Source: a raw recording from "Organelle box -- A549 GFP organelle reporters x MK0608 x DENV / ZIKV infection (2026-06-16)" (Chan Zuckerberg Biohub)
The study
Live A549 human lung adenocarcinoma cells carrying a GFP organelle marker and an mCherry virus reporter are filmed with or without dengue or Zika virus, and with the viral genome replication inhibitor MK-0608 or its solvent DMSO.

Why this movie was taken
It is one field of well B1, uninfected with 30 µM MK-0608, one of four conditions filmed with this marker (uninfected or dengue-infected, each with DMSO or drug). Nobody chose it for what it shows. Top left: GFP-SEC61B, endoplasmic reticulum marker (maximum projection, perhaps not the cells' whole depth). Top right: label-free phase, one plane. Bottom left: mCherry pAL40, dengue infection sensor; from general knowledge, such sensors are ER-anchored and move into the nucleus when cut by viral protease. Bottom right: merge, GFP green, mCherry magenta. Spinning-disk confocal, 0.353 µm per pixel. Four frames, at 0, 6, 12 and 18 h after the first; the time of drug addition is not given. Cells can move, divide or detach unseen between frames. Fluorescence is reduced in size, gamma 0.7, fixed contrast; the brightest parts can saturate. No bleaching, drift or focus correction.

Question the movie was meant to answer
Without virus but with the drug, what do the cells, the ER marker and the sensor look like over 18 h, and do they change?

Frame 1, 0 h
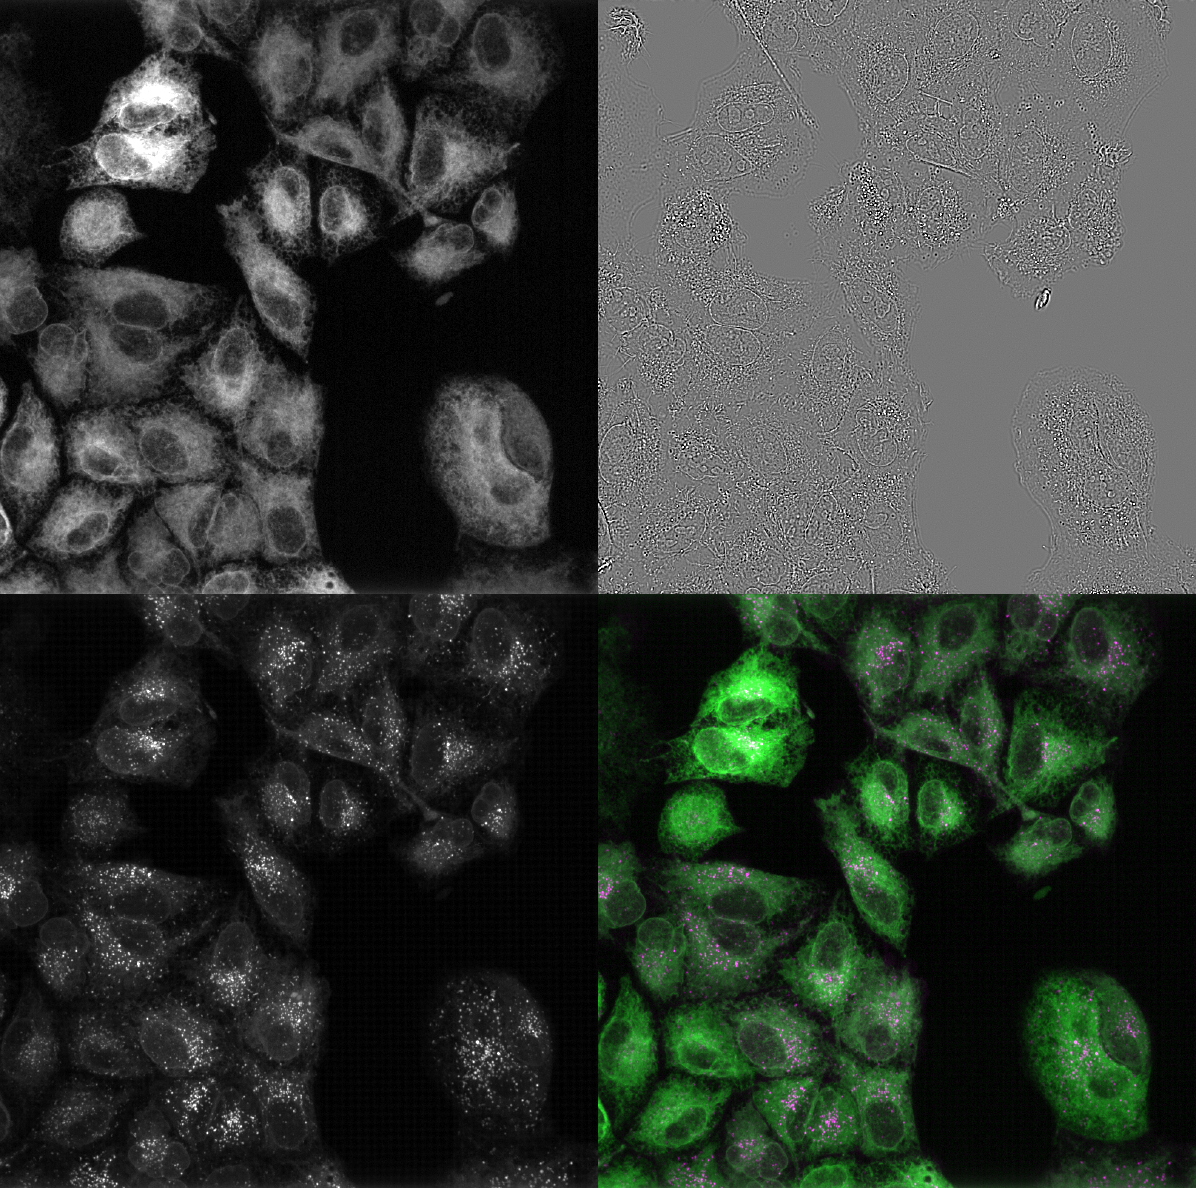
These A549 lung epithelial cells carry SEC61B, a subunit of the channel that passes new proteins into the ER, fused to GFP, so the marker outlines the ER and the nuclear envelope continuous with it. The mCherry sensor probably sits on ER membrane; in infected cells, dengue protease would cut it and free mCherry to enter the nucleus, as in a published ER-anchored reporter (PMC9640912). MK-0608 is a nucleoside analogue that blocks viral RNA synthesis. With no virus here, any change would reflect the drug's effect on the host or ordinary culture behaviour, though only the DMSO wells can separate these.

At this point the cells are mostly spread and attached, in islands beside open substrate, which takes up about a quarter of the field. Their ER looks intact: dense around the nucleus, thinning to a lacy network at the edges, with smooth nuclear rims. The neighbouring pair with very strong SEC61B probably just expresses more of it. What looks like one very large cell is probably two cells: a larger body with two nuclei, one half hidden under dense ER but visible with its nucleoli in phase, and a dimmer neighbour with its own nucleus, set off by a curved dark border.

The sensor gives a faint ER-like haze and nuclear rim, and nuclei are not filled, as expected if it is uncut. Its bright puncta cluster beside nuclei, where SEC61B is barely raised; they are probably lysosomes, where mCherry resists proteases (PMC10085801), although aggregates are possible.

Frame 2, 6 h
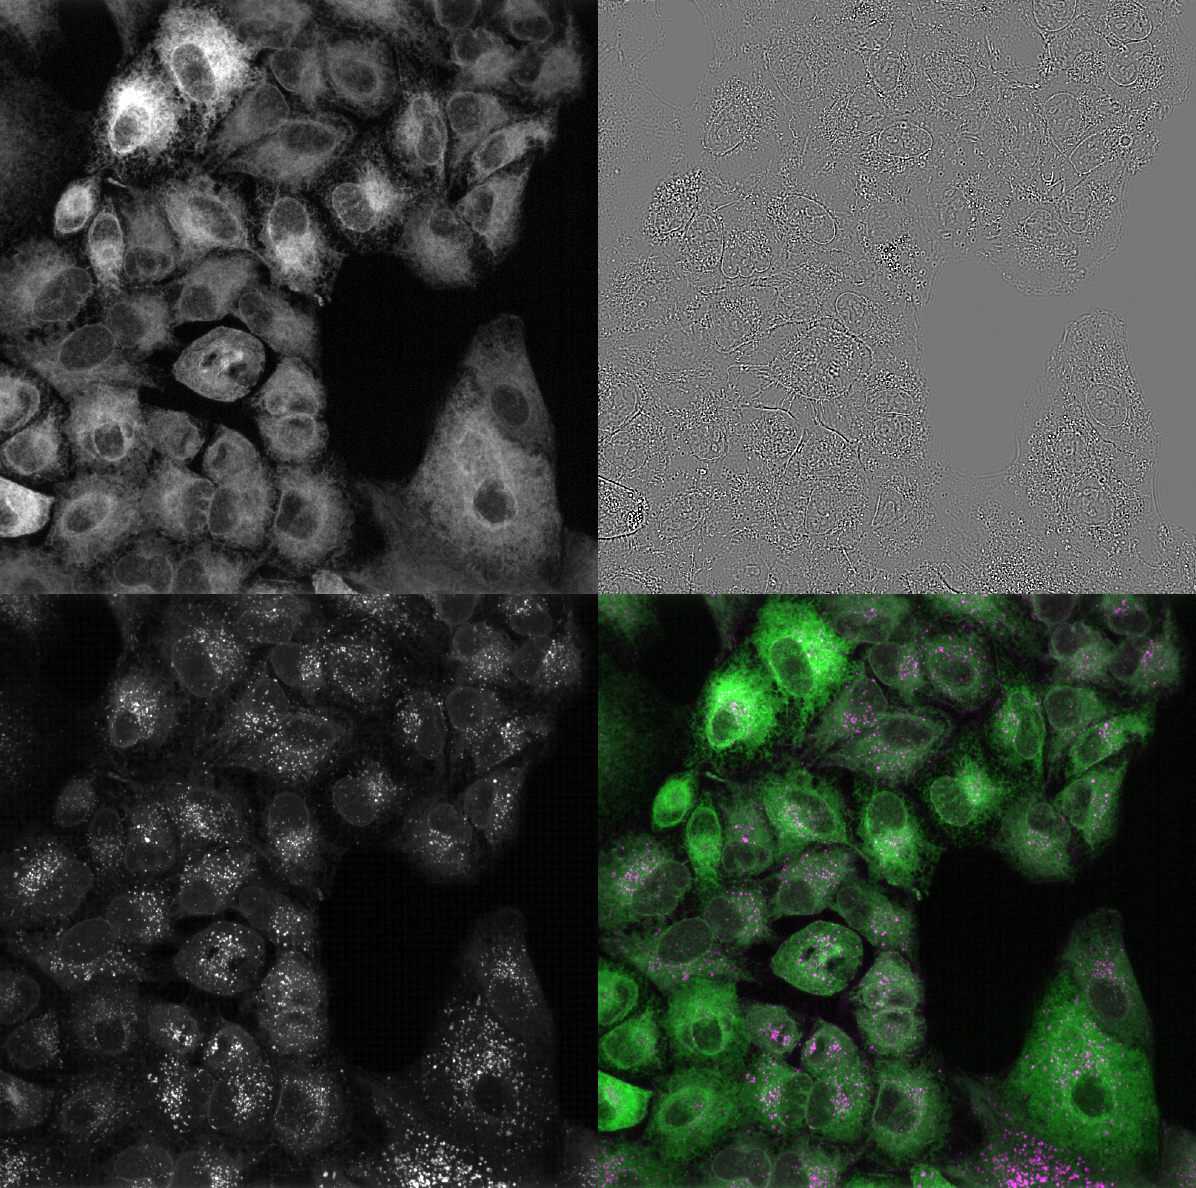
The cells are still motile and apparently cycling, so six hours in this medium has not stopped either. They have filled most of the gap within the upper island, and open substrate has roughly halved, through migration and probably division. One cell in the middle of the sheet has partly rounded up, trailing fine retraction fibres, and has lost its smooth nuclear rim. SEC61B and the sensor both leave two separate dark patches, about 14 µm apart, with ER and puncta between them. These are probably condensed chromosomes, and two masses fit anaphase or telophase better than a single metaphase plate, though no DNA label confirms it. Just beside it, two small rounded neighbours with narrow, compact dark nuclei look like daughters of a recent division, although the division itself fell between frames.

The strongly expressing pair have drawn apart, both still bright, which fits stable expression differences. The very large cell and its dimmer neighbour have spread and are now easier to tell apart by their different SEC61B levels. The neighbour has one nucleus. The large cell still has two, the upper one visible in phase but mostly masked by overlying ER in SEC61B, so it appears binucleate.

Interphase ER remains a perinuclear mass with a lacy edge. The sensor still leaves interphase nuclei unfilled and keeps its juxtanuclear puncta, giving no sign of cleavage, as expected without viral protease.

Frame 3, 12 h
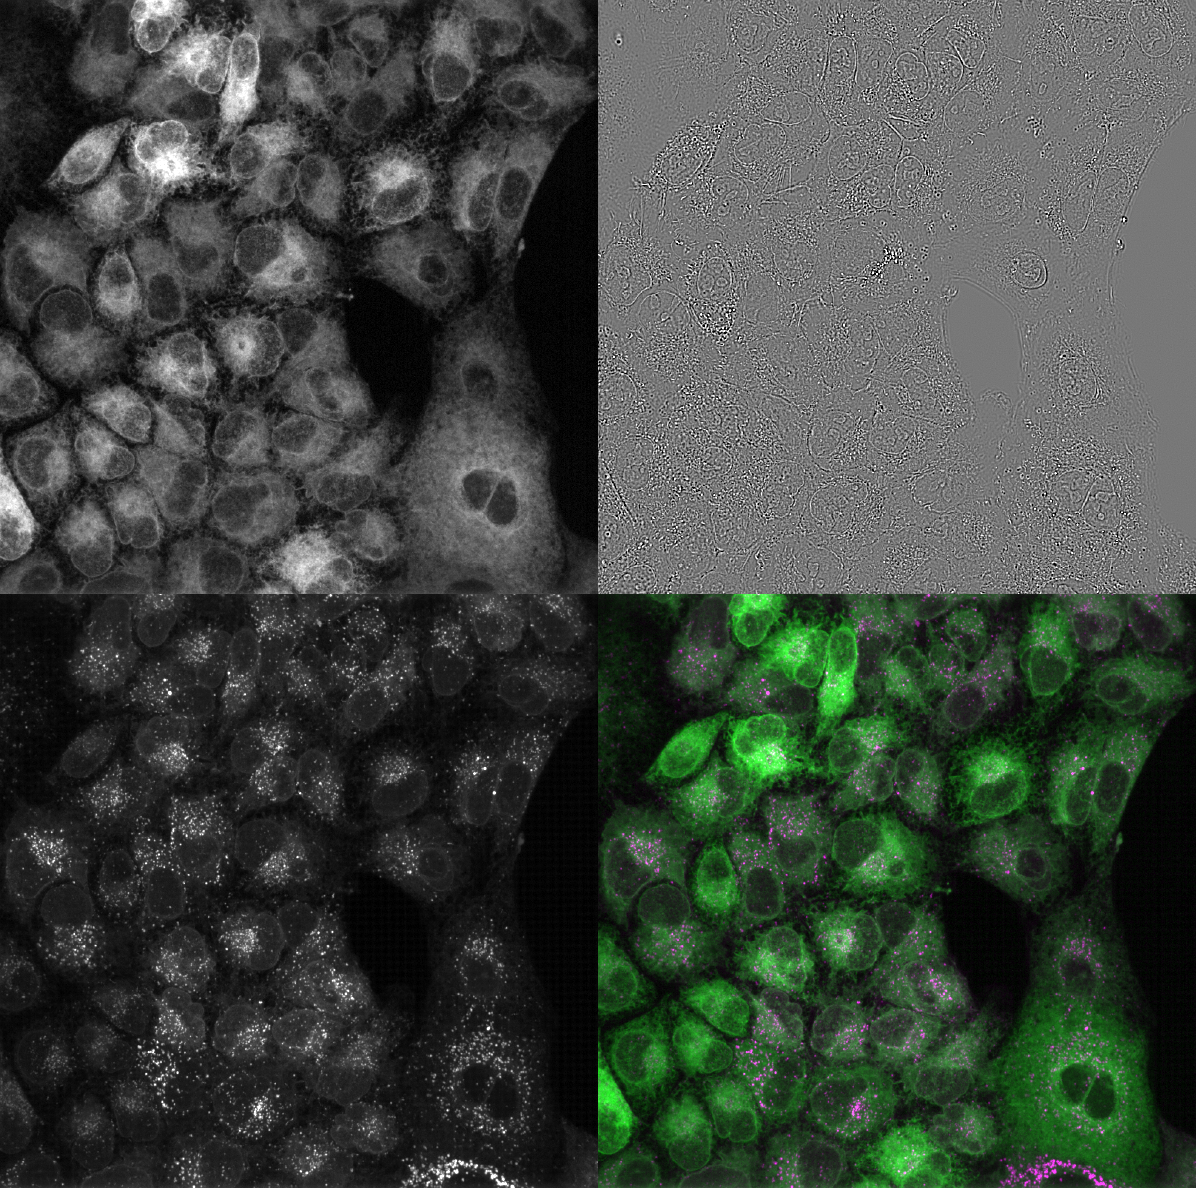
The sheet is still closing its gap. Cells of the upper island have now met the dim neighbour of the very large cell on the far side, enclosing the remaining substrate as a hole about 25 by 40 µm. Their shared outer edge is a smooth concave arc, which suggests a margin under tension, probably from actomyosin; in other epithelia, concave edges advance mainly by purse-string contraction (PMC12527913).

The large cell's two nuclei have moved side by side and press together, with SEC61B along the line between them. Both were already there at 6 h, so this is nuclear repositioning in a binucleate cell, with no new nuclear division needed.

The mitotic-looking cell is no longer recognisable. Its neighbourhood contains interphase cells with re-formed or intact nuclear rims, compatible with mitotic exit, but no daughters can be assigned. Where there were two very bright SEC61B cells there are now four, some of them small. This suggests that the pair divided and passed on their high expression, although bright cells may also have crawled in.

Several nuclei look lobed or indented beside dense ER, yet the lacy periphery persists. Sensor puncta remain clustered and nuclei unfilled, so there is still no sign of cleavage.

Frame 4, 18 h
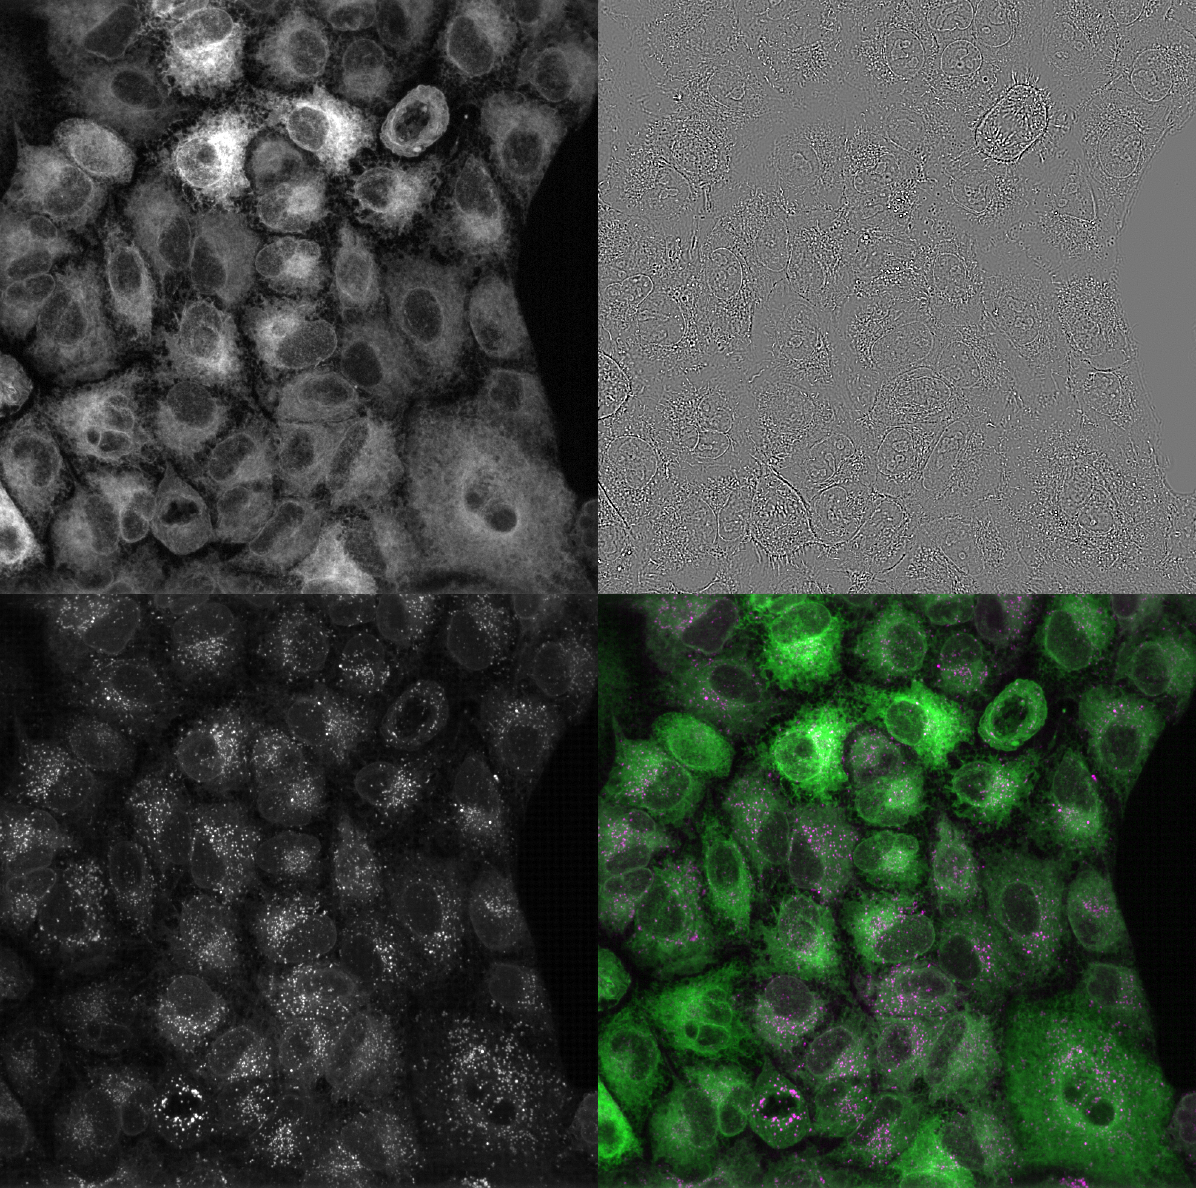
The sheet has sealed its internal gap: cells now occupy the substrate hole that was open at 12 h, presumably by crawling in and spreading, while the outer margin keeps its smooth concave arc. Cells are also still entering mitosis. Two have lost a smooth nuclear rim, with SEC61B encircling an irregular dark centre, probably condensed chromosomes and spindle; in mitotic cells the spindle lies in a zone largely free of ER (PMC9066052). The upper one is rounded in phase, and both carry fine projections that resemble retraction fibres. In the lower one, sensor puncta ring the centre, as organelles excluded from the spindle region would.

The large cell remains binucleate: phase still shows two nuclei side by side. In SEC61B their dark areas look smaller and unequal, probably because ER now lies over much of them, so the nuclei need not have shrunk. Another cell has several nuclear compartments, possibly from faulty division or a lobed nucleus; similar cells also occur in the uninfected DMSO wells, so they need no drug effect.

Elsewhere, ER stays perinuclear and lacy, and interphase nuclei remain unfilled by the sensor. Over 18 h the drug-treated sheet shows no gross ER damage or sensor cleavage.

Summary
These A549 cells maintain a continuous ER and nuclear envelope, marked by GFP-SEC61B, while they crawl, join and divide as an epithelial sheet. At 0 h they form islands with dense perinuclear ER, lacy edges and mostly smooth nuclear rims; about a quarter of the field is bare. By 6 h they are more crowded, one partly rounded cell has two ER-free patches that fit separating chromosomes, and a small pair beside it looks newly divided. By 12 h the upper island has met the dim neighbour of a very large cell, enclosing a small hole behind a smooth concave outer margin. The mitotic-looking cell is no longer recognisable, and no daughters can be assigned to it. By 18 h cells fill the hole, only about a twentieth of the field is bare, and two more cells look mitotic, with SEC61B around irregular dark centres. The ER therefore seems to reorganise with the cell cycle while interphase cells keep their usual layout. The very large cell is binucleate throughout. The sensor remains as faint haze, nuclear rims and juxtanuclear puncta, and interphase nuclei stay unfilled, as expected without viral protease.

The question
Largely answered for gross effects. In all four frames the uninfected, drug-treated cells mostly stay attached, their interphase ER keeps its perinuclear mass and lacy edge, and the sensor shows no nuclear filling. What changes is the sheet: denser by 6 h, joined by 12 h and sealed internally by 18 h, with mitotic-looking cells at 6 and 18 h. Two uninfected DMSO fields also close their gaps, with similar ER, puncta and unfilled nuclei. Infected cells in DMSO show that both readouts can respond: the sensor fills some nuclei by 6 h and most by 12 h, and SEC61B gathers into dense juxtanuclear masses. Thus 30 µM MK-0608 causes no obvious ER collapse, mass death or false sensor signal here. With one well per condition, few mitoses and no time of drug addition, subtle toxicity, slowed growth or mitotic error cannot be excluded.

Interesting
1. Some nuclei are double or divided: phase shows two nuclei in the large cell from 0 h, pressed together at 12 h, and another cell has several compartments at 18 h. Failed cytokinesis before filming, fusion or lobing could explain this. DMSO fields contain similar cells, so the drug is not needed for it; whether it changes their frequency is untested. High confidence for binucleation, low for its origin. Test with a DNA and membrane label, frames every few minutes, and counts across many fields.

2. Sensor puncta vary greatly between cells. A cell at the lower edge carries exceptionally bright puncta at 6 h, and a dense arc surrounds a nucleus there at 12 h, with only modest SEC61B. A DMSO field holds a similar cell, so this could reflect lysosomal build-up, high expression or aggregation unrelated to the drug. The variation is clear, its cause uncertain. Test with LysoTracker or LAMP1, and with autophagy inhibitors.

3. The sheet's free margin forms a smooth concave arc at 12 and 18 h, suggesting supracellular actomyosin tension. In other epithelia, concave edges close by purse-string movement and their ER becomes sheet-like (PMC12527913). The shape is clear, the tension a guess. Test by imaging actin, myosin and marginal ER, cutting the margin with a laser, or adding blebbistatin.

